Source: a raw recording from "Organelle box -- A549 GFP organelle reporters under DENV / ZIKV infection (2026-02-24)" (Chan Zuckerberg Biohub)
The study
Live A549 human lung adenocarcinoma cells, each well carrying one GFP-tagged organelle marker, were imaged in 3D every 6 h on a spinning-disk confocal, in two uninfected replicate wells, a dengue-infected well and a Zika-infected well per marker.

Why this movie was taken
It is one of 9 dengue fields (well C3) for this marker, in a collection that also has 9 Zika fields (D3) and 17 uninfected fields (A3, B3). It was not chosen for what it shows. Left: GFP-tagged VPS35, a marker for retromer/endosomes, as a maximum projection that may not span the full cell depth; gamma 0.7, fixed contrast, brightest parts can saturate. Right: label-free phase of the same field, one plane, reconstructed from brightfield. No channel reports which cells are infected. Only 4 frames, at 0, 6, 12 and 18 h after the first; filming began a few hours after virus was added, dose not given. Scale 0.352 µm per pixel. Cells can move, divide or detach unseen between frames. No correction for bleaching, drift or focus was added. Fields of one well may overlap and are not independent replicates.

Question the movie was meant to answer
In a dengue-exposed well, do the VPS35 signal, the cells' shape or their number change over 18 h, and if so how?

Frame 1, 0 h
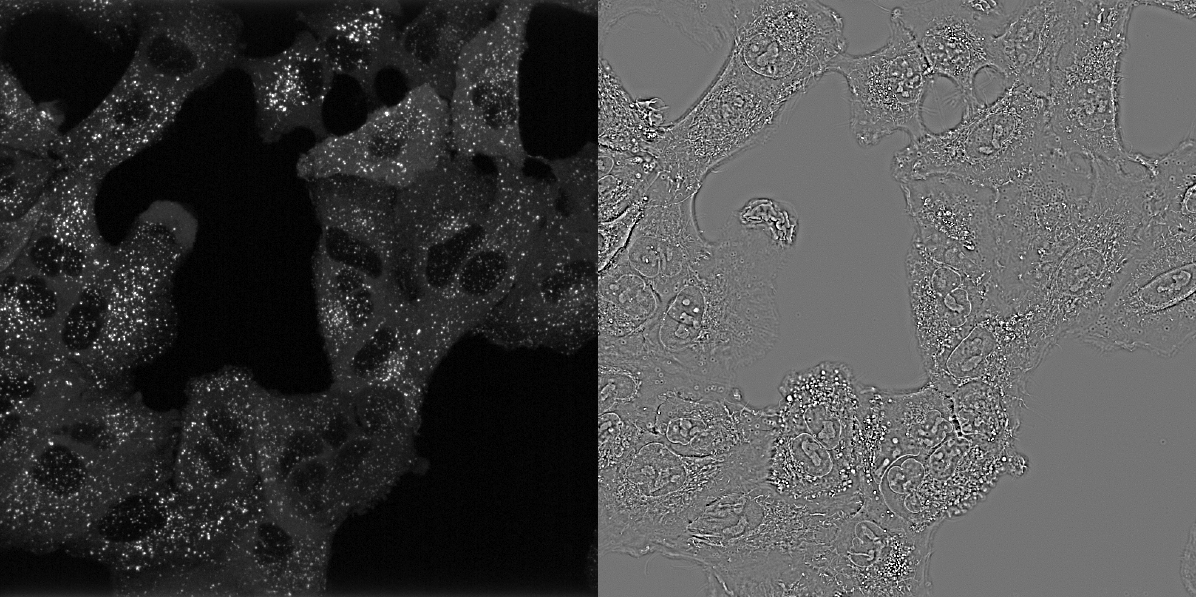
These A549 lung epithelial cells sort endocytosed membrane proteins through retromer, and tagged VPS35, a core subunit, shows where that machinery sits. Retromer cycles between cytosol and endosomes. On the endosome it gathers cargo into carriers bound for the Golgi or plasma membrane, sparing it from lysosomal degradation. In other cells, dengue enters by endocytosis and fuses mainly from late endosomes [PMC2592694], then replicates on remodelled ER. The experiment asks whether exposure changes retromer endosomes, cell shape or cell number, although nothing here identifies infected cells.

The cells form a living, incomplete sheet, mostly flat and spread around open gaps that take up about a third of the field, with intact nuclear outlines and nucleoli in phase. VPS35 labels many separate puncta over a dim cytosolic pool, as expected for retromer cycling on and off endosomes. Nuclei exclude the diffuse signal; spots over them are probably endosomes above or below, merged by projection. Cells already differ: two neighbours near the top hold dense clusters of bright puncta, one cell beside them has a brighter cytosolic pool, and several lower cells are strongly granular in phase, one with a lobed nucleus. At the central gap, a smooth VPS35 cap almost without puncta coincides with a crumpled, dense structure in phase, perhaps a thick ruffle, a group of blebs or a retracting edge. With virus added hours earlier, this is not an uninfected baseline.

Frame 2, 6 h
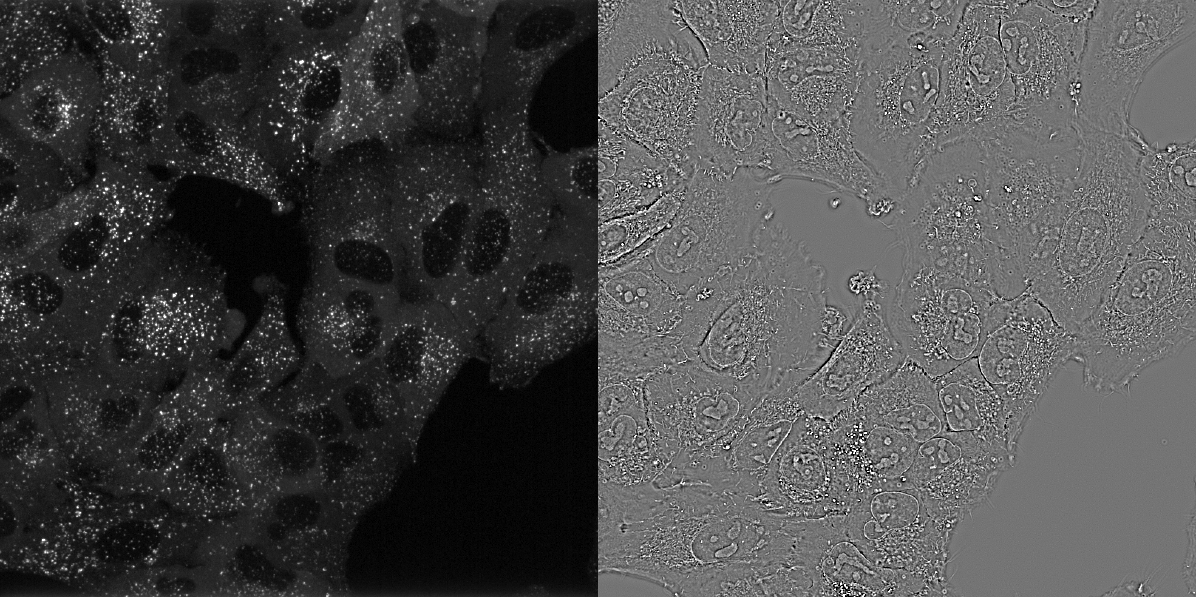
The cells are closing the sheet: those around the central gap have spread and moved into it, shrinking it from about 5,600 to 1,600 µm². The gaps along the upper side are filled or narrower, and the large lower-right gap remains. A hand count finds roughly 38 nuclei against 32 at 0 h, from division, immigration or both, unseen between frames; because covered area grew as well, nuclei are no more densely packed. Cells stay flat with intact nuclei, and none is clearly rounding up, so there is no sign of widespread virus-induced death. This looks like ordinary A549 migration and growth, though it cannot rule out infection.

VPS35 remains punctate over a cytosolic pool, so retromer is still on endosomes. One gap-edge cell gathers its puncta beside the nucleus, leaving a thin, puncta-poor lamella in front. Probably dynein carries endosomes inward while actin drives the edge outward, a common layout in crawling cells. The large cap seen at 0 h is gone, and smaller smooth VPS35 caps, each under about 10 µm, sit on other gap-facing edges, one at the tip of a tapering cell. They match knobbly clusters in phase. Cytosol-filled blebs, ruffles or retracting edges all fit, and single frames cannot separate them.

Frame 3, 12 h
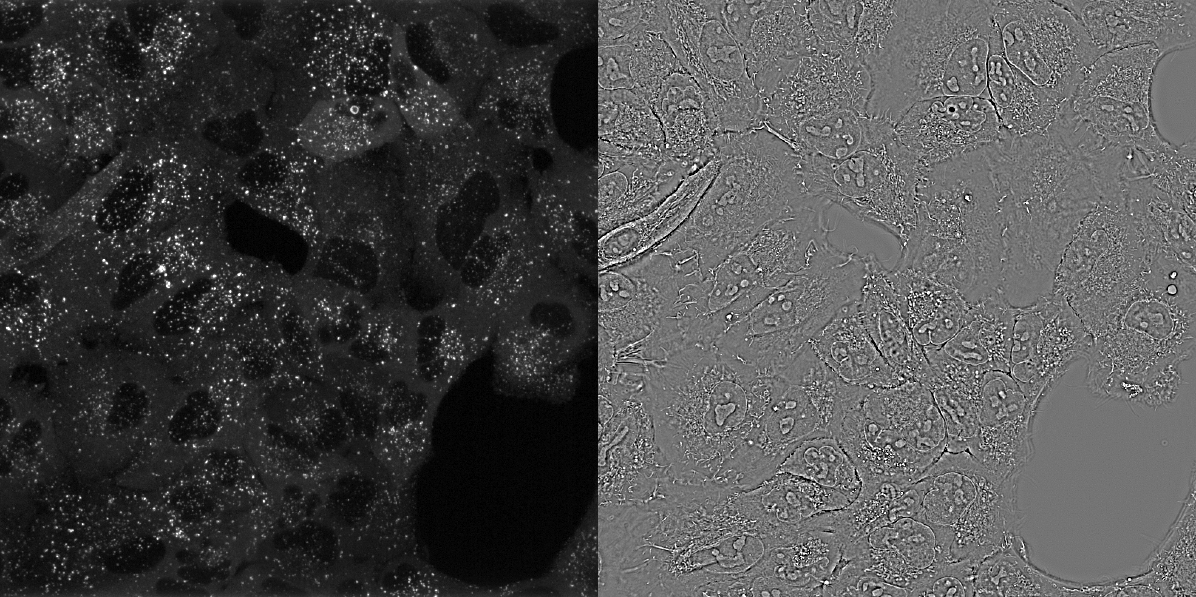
The sheet keeps closing: neighbours have spread over most of the central opening, leaving a smooth-edged pocket of about 400 µm², and cells now curve around a smaller lower-right gap. More nuclei, roughly 46 by hand count, fit continued growth or inward movement. Two adjacent cells in the upper sheet now share the brighter cytosolic VPS35 seen in one cell there at 0 and 6 h, perhaps as daughters of an unseen division. The cells remain largely flat with intact nuclear outlines, some of them lobed among the lower cells, so widespread cell death is not evident.

Retromer remains mostly on scattered puncta. In one of those bright cells VPS35 now outlines a ring about 2.5 µm across, matching a round body in phase that overlaps the edge of the nucleus: probably retromer on the membrane of an enlarged endosome or macropinosome pressed against the nucleus. In other cells VPS35 is found on the recycling tubules of macropinosomes [PMC8325962]. One such vacuole is not evidence of infection. The caps around the central gap are gone, so those edge structures lasted no more than hours. A cell advancing into the lower-right gap carries a small new crumple in phase near its front, but VPS35 puncta reach most of the way to that edge, so it is not another smooth cap; it may be a dorsal ruffle.

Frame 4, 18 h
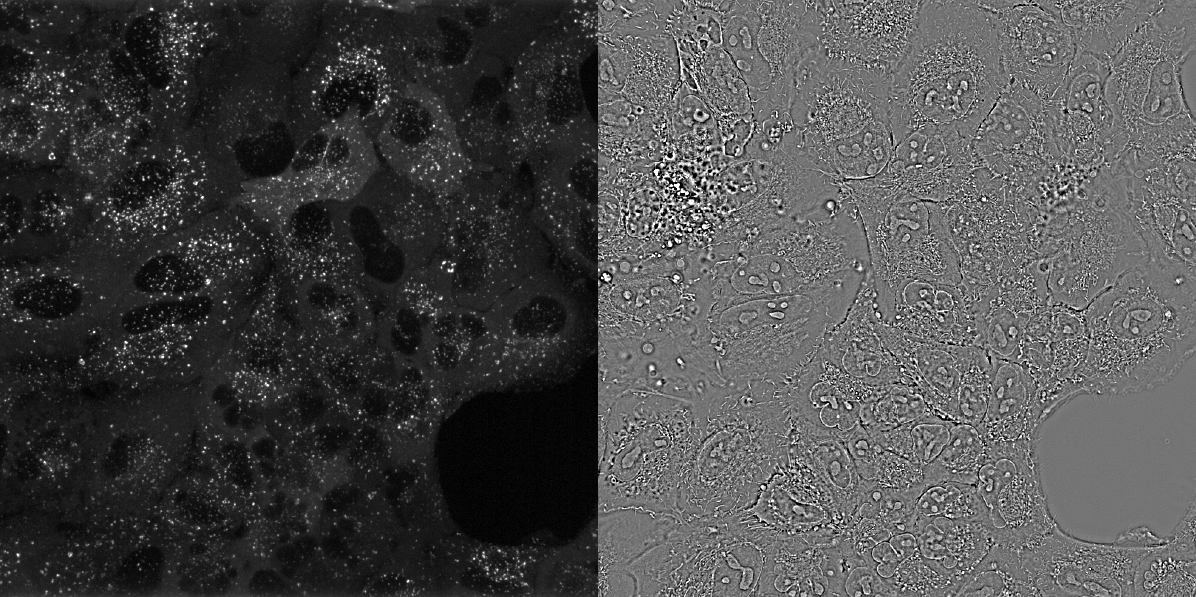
The sheet is nearly closed, with gaps now under a tenth of the field: a thin, puncta-poor lamella covers the central pocket, with dim cytosolic VPS35 and smooth phase where bare substrate lay, and cells have advanced into the lower-right gap. Nuclei number roughly 50 by hand count. Below the centre, many of the small VPS35-free profiles are lobes of one nucleus: phase shows scalloped, clover-like nuclear outlines there. Similar lobing was present in lower cells at 0 h and occurs in uninfected fields, so it points to the irregular nuclei of this cell line rather than to infection, and profiles overstate cell number.

New at 18 h is a patch of coarse granules and round bodies in phase among the upper-left cells, with a smaller patch at upper right. The slender, strongly contrasted cell that lay along the upper-left sheet through 12 h is no longer there, and the large patch overlaps its former place. It may have died and left debris on the sheet, or moved out of view unseen. VPS35 puncta and intact nuclei persist beneath, which favours debris above living cells. Infection is possible but untested.

Retromer remains mainly punctate. The bright cell's VPS35 ring is gone, so that vacuole was probably transient. The cell has stretched between neighbours, and a VPS35 line about 10 µm long divides its nucleus where phase shows a matching fold, so cytosol in a nuclear cleft is likelier than an endosomal tubule. Detected puncta are sparser in the lower cells, and field-wide they have fallen about a fifth since 0 h, from 7.7 to 6.2 per 100 µm². Uninfected fields fall by 5 to 19%, so crowding, focus or bleaching may suffice. Across 18 h, closure dominates, with no sheet-wide retromer collapse or cell loss.

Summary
Retromer, followed here through its subunit VPS35, cycles between cytosol and endosomes, where it diverts membrane proteins from lysosomal degradation toward the Golgi or plasma membrane. At all four times VPS35 marked many puncta over a dim cytosolic pool, so endosomal recruitment persisted while the cells rearranged.

At 0 h the A549 cells formed an incomplete sheet, with gaps over about 35% of the field. By 6 h cells had spread into the central gap, and one edge cell held its puncta beside the nucleus behind a puncta-poor lamella. Smooth VPS35 caps, probably ruffles or blebs, marked some free edges at 0 and 6 h. At 12 h only a small central pocket remained, and one bright cell carried a VPS35 ring. By 18 h a thin lamella covered the pocket, the ring was gone and gaps filled about 7% of the field. Nuclei rose from roughly 32 to 50 by hand count, through division, immigration or both, nearly in step with covered area. At 18 h coarse granules appeared in phase, mainly where a slender upper-left cell had been until 12 h.

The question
This movie answers partly. It describes the changes but cannot assign them to dengue. VPS35 stays punctate, without sheet-wide collapse. Detected puncta fall from 7.7 to 6.2 per 100 µm², most in the lower cells, and the cytosolic signal dims slightly; three uninfected fields lose 5 to 19% of puncta density over the same time, so this decline of about 19% is at the edge of the control range and needs no viral cause. Cells change shape as they migrate and fill gaps, most from 0 to 6 h; the uninfected fields close their gaps too, and also show smooth edge caps and lobed nuclei. There is no widespread rounding or loss, although one cell may have died or left. The 18 h granular patches are a local change of unknown cause. One dengue field against a few controls cannot exclude a small effect, and without an infection marker, infected cells cannot be compared with their neighbours.

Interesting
1. The VPS35 ring at 12 h, about 2.5 µm across, matches a round phase body against the nucleus. It probably marks an enlarged endosome or macropinosome (moderate confidence). Minute-scale imaging with fluorescent dextran and Rab5 or Rab7 would test its origin and fate.

2. The smooth VPS35 caps over crumpled edges at 0 and 6 h contain diffuse signal with few puncta. They probably reflect thick cytosol in ruffles or blebs rather than retromer recruitment (moderate confidence), and their presence in uninfected fields argues against a dengue-specific structure. A cytosolic volume marker, an actin label and rapid 3D imaging would separate these.

3. Several lower cells have lobed nuclei, seen from 0 h and most obvious at 18 h, where scalloped outlines in phase match clusters of VPS35-free areas. Faulty division or crowding could shape them (lobing itself: moderate to high confidence; cause: low). DNA and lamin labels would show whether lobes are joined. Viral antigen staining would show whether these cells or the granular patches coincide with infection.

